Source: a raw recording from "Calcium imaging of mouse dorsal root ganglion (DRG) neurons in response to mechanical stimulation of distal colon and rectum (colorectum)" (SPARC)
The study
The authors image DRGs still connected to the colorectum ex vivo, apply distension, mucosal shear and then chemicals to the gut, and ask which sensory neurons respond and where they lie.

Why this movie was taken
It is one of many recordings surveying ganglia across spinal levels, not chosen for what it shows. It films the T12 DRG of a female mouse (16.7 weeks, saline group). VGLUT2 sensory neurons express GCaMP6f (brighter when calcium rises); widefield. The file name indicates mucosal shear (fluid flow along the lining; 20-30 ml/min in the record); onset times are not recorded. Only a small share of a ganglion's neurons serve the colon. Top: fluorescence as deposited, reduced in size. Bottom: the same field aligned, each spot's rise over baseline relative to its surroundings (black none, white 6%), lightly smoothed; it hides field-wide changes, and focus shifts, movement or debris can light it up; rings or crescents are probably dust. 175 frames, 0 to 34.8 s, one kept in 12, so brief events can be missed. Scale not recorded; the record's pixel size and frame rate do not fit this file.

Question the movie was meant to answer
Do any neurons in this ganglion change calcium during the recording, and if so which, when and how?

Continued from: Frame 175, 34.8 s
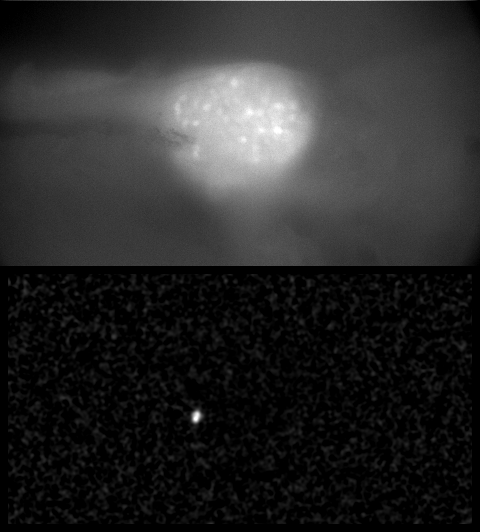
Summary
Sensory cell bodies in this T12 ganglion send axons toward the body and spinal cord. Spikes that reach a soma admit calcium, which brightens GCaMP6f until pumps and buffering lower it. Most resolved somata stayed at baseline; four fixed sites near the trunk end changed, each on its own schedule.

The trunk-side site was high at 0 s, eased slowly, fell faster from about 9.4 s and reached background by 18 s. The third spot crept up from about 4.8 s, plateaued at 8.2–10.2 s, partly declined, climbed again from 16.8 s to a peak near 20 s about 1.6 times the first, fell faster from about 26.4 s and was at rest by 33 s. The site just across the debris rose at about 1–4 s and 19–21 s, then from 26.2 s to the end. The "possible second neuron", deeper in, held about 2% from 4 s and faded by 15.6 s; it is a different place.

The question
Yes, probably. The third spot is the clearest: a bright body appears in a gap between two somata that stay put, becomes brighter than both, and disappears again. The ganglion and debris moved by only small fractions of a soma and kept their sharpness, so movement does not explain these signals. The same sites recur in other recordings of this ganglion: the third, across-debris and deep sites at another focal level during shear, and the trunk-side site late in a distension recording. Recurrence favours somata. Whether shear drove them is unknown: stimulus times are missing, activity began before the film, and no common onset is seen. Colonic origin is also untested, although T10–L1 ganglia do hold colonic splanchnic afferents (PMC6288476).

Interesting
1. These signals rise over seconds. The fastest step here was about 1% per 0.2 s after smoothing, whereas related colorectal recordings required 3% within 200 ms (PMC6513768); one soma in the other shear recording jumped that sharply. Mucosal afferents are usually silent at rest and fire brief bursts (PMC6288476), so low-rate spontaneous firing or non-spiking calcium entry is plausible. About 5% of sensory somata fluctuated without stimulation in vivo (PMC5898788). Confidence is high in the slowness, low in its cause. Timestamped, repeated shear, then tetrodotoxin or nerve block, would separate these.

2. Three of the four sites border the debris. Handling damage that leaves nearby cells excitable is possible, but the deep site, and other somata active in the other shear recording, lie away from it. Comparing ganglia without debris, and a no-flow control, would test this.

3. The across-debris site has two lobes that brighten together. They could be two touching neurons, perhaps coupled; in mouse ganglia neuron–neuron dye coupling rose from 0.7% to 12.1% after colitis (PMC4602093), so it should be rare in this saline animal. Confidence is low, since one irregular soma would look similar. Confocal imaging should resolve the cells; if there are two, gap-junction block would test coupling.

